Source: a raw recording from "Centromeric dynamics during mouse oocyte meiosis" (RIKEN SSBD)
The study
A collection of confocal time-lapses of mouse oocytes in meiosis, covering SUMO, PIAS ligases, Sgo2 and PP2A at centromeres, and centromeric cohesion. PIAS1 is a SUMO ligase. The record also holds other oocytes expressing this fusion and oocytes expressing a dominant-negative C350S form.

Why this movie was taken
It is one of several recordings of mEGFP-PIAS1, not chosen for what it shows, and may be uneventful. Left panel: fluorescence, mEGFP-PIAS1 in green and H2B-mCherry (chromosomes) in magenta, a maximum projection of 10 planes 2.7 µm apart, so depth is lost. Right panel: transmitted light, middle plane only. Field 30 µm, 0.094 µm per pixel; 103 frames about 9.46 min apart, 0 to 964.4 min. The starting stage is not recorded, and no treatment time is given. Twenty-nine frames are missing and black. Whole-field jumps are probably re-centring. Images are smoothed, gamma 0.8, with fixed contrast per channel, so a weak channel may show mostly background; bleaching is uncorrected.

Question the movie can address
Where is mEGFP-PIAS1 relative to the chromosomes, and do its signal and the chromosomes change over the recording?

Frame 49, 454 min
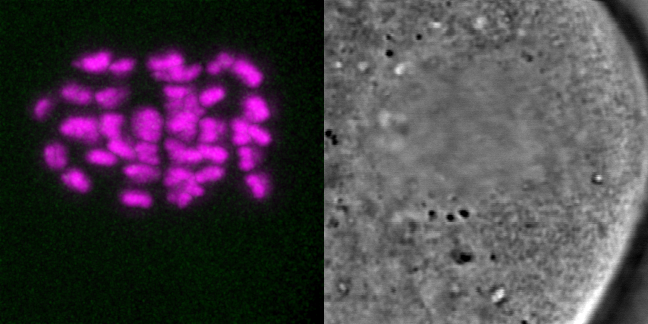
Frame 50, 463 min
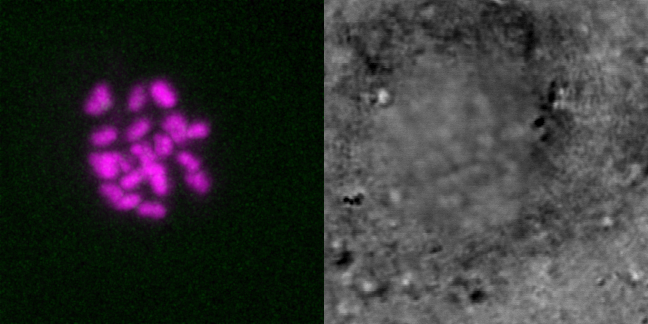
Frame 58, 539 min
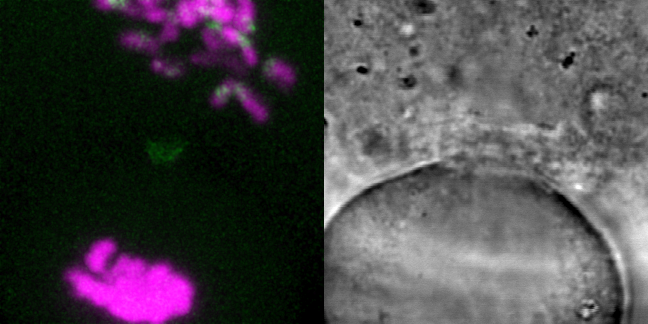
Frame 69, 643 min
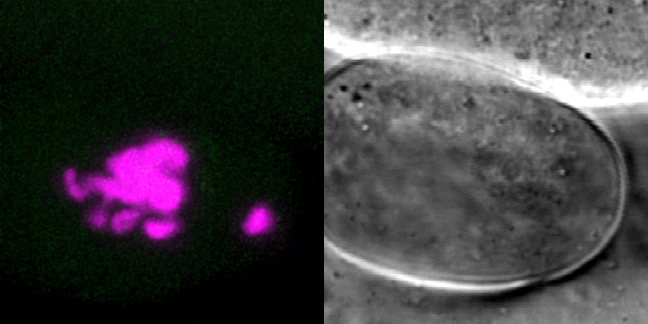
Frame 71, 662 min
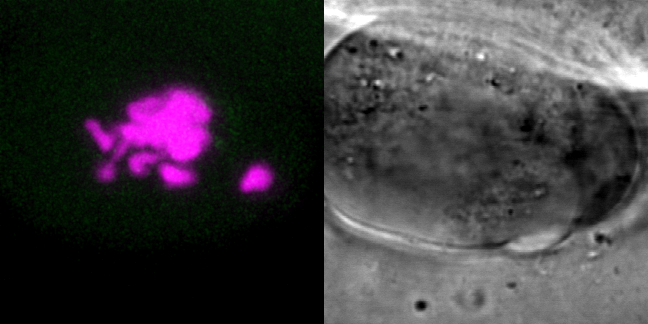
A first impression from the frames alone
A brief pulse of bright, rod-like PIAS1 on dyads as the oocyte enters meiosis II, partly extending past the chromatin. Seen: through meiosis I PIAS1 is only weakly and diffusely enriched on bivalents. By 539 min bright patches sit at dyad margins, peaking at 548-558 min, and at 548 min a short thin rod projects from one dyad's end beyond its H2B signal. Dyads still visible at 577-586 min are dimmer. Inference: PIAS1 may load on pericentromeric chromatin, kinetochores or short fibre stubs when sister attachment is being reset for meiosis II. A projection past H2B is hard to explain by uniform coating; it might be stretched centromeric chromatin with little H2B-mCherry, a fibrous corona or microtubules. The dimming could partly be selection, because many dyads had left view.

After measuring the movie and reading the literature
PIAS1 gathers on egg chromosomes after first division
In all three eggs filmed through the first division, the SUMO enzyme PIAS1 then gathered in bright patches on the chromosomes kept by the egg, and in one of the three it also lit thin strands of stretched chromosome material.

What is untested comes first: there is no centromere, microtubule or DNA-bridge marker and no uninjected control, so where exactly PIAS1 sits and why are inferences.

What is seen is robust. Through meiosis I, mEGFP-PIAS1 is barely concentrated on bivalents. After the homologues part, the set kept by the egg acquires bright patches and short rods, strongest at frames 59-60 here, while the polar-body set beside it stays dim. This happens in 3 of 3 oocytes that pass anaphase I, each on its own clock, roughly 75-95 minutes later. It does not happen in the one oocyte without anaphase, nor in 2 of 2 with the C350S form, though the latter's display scale, set by a very bright nucleus, weakens that comparison.

Two parts of the first reading need narrowing. 'Brief' is not shown: the dyads drift out of view here, and in L13, the one oocyte followed onward, the signal drops and then returns during meiosis II. And the rod passing the chromatin edge lies, on average, only half a micron from it, within blur and the 1-2 pixel registration uncertainty.

A clearer case comes from one sister movie. In L15, chromosomes are pulled apart in early meiosis II and green strands trail from them. Strands 2-3.5 µm from any chromatin mass still carry faint H2B, which is not bleed-through: isolated green midzone caps show none. That favours stretched chromatin over microtubules or a corona. But it is 1 of 3 oocytes, with lagging chromatin, and excess PIAS1 may have caused it. Some apparent bridges could also be projection overlap, since each channel is projected separately; projection cannot produce the foci or recurring colinear H2B. Not every metric agreed: the foci-to-cytoplasm ratio is also high early in L14, when cytoplasm is near zero, and only the noise-scaled measure separates them.

The core is probably known. PMC12436617, the nearest paper I opened, credits Ding et al. 2018 with a PIAS/SUMO requirement for pericentromeric cohesin after anaphase I. I infer that this is the source and that FigS2C shows this accumulation, but I could not open it. What remains possibly new is PIAS1 on stretched strands (one oocyte) and its return in meiosis II (one oocyte); neither appeared in the open searches. SUMO is already tied to centromeric decatenation and ultrafine bridges, so this is a new case of a known kind.

Decisive tests: satellite, CENP-C and PICH labels, endogenous PIAS1, and C350S at matched expression.

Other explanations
1. Channel motion/misregistration: under 5% for L15 threads, about 20% for the short projections in L17. FOR: 1-2 px offsets occur and 9.5-min sampling cannot exclude motion. AGAINST: threads recur over frames and carry colinear H2B.
2. Microtubules/fibre stubs: about 5%. FOR: threads lie along the pull. AGAINST: H2B along them that is not bleed-through.
3. Kinetochore corona: about 10% for the short rods, under 5% for L15 threads. FOR: dyad ends, no centromere label. AGAINST: strands of several µm.
4. Overexpression aggregates: about 10%. FOR: cytoplasmic green rises; round blobs far brighter than the dyad foci fill the dying polar body (contrast 40.8 at frame 98). AGAINST: stage-linked in 3 of 3, absent in L14 and on polar-body chromatin at the same time.
5. Abnormal DNA linkage caused or exposed by excess PIAS1: about 30% for L15's threads. FOR: 1 of 3, with lagging chromatin; PIASgamma is tied to Topo II. AGAINST: accumulation itself also occurs in L17 and L13.
6. Projection overlap: about 10% for apparent 'bridges' between two bodies. FOR: each channel is projected separately. AGAINST: cannot create bright foci or repeated colinear H2B.
7. C350S absence is display scaling: about 20%. FOR: scale set by a bright nucleus (174 at frame 1). AGAINST: focal z at most about 3.5 at sampled frames versus 34-69 at the L17 and L13 peaks and 22-37 in L15.

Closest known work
Nearest paper opened: PMC12436617 (find passages). Same: mouse oocytes, and it credits Ding 2018 with a PIAS/SUMO requirement for pericentromeric cohesin after anaphase I. Differs: no PIAS1 imaging in the passages read. Left as new against it: PIAS1 on stretched chromatin strands (1 oocyte) and its return in MII (1 oocyte).
Ding et al. 2018 Curr Biol: not open, not opened; probably contains the accumulation.
PMC1762334 (opened, find passages): human PIASgamma directs Topo II to centromeres for decatenation. Same family and site; differs: mitosis, paralogue, loss of function.
PMC6955592 (opened): no SUMO passage returned; not informative.
PMC11806350, PMC10497417 (not opened, abstracts): SUMO with PICH/ultrafine bridges in somatic cells; no PIAS1 on threads in the abstract.
PMC6679583, PMC5222697 (not opened): C. elegans oocyte SUMO and GEI-17/PIAS on the ring complex and central spindle.
PMC7617652 (not opened): SGO2 'cohesin bridge' in human oocytes; similar geometry, different protein.

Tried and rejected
Clock-time cause: not supported (L14, n=1). Bleaching as cause of dimming: not favoured; cytoplasm rises 8.3 to 11.2 over frames 59-63. Bleed-through: rejected for L15 threads. Adverse or limiting results: the foci/cytoplasm ratio is unstable when cytoplasm is near zero and reaches 6.9-7.7 in L14 early MI (frames 12-16), similar to L15's peak of about 7.5, so the ratio alone does not separate them; the z measure does (6.9-8.6 versus 37 at L15 frame 68). L14 z drifts up to about 10 late, and L13 z is 11 at frame 4. One L15 tuft keeps green 110, 140, 126 while red falls 34, 38, 15. Caps next to polar-body chromatin show some red (ratio 0.115 at L17 frame 59), so only isolated caps were used. First L17 rod profile used wrong coordinates; first registration failed and was redone. Some pixels at frames 59-60 reach 255, so peaks are lower bounds.

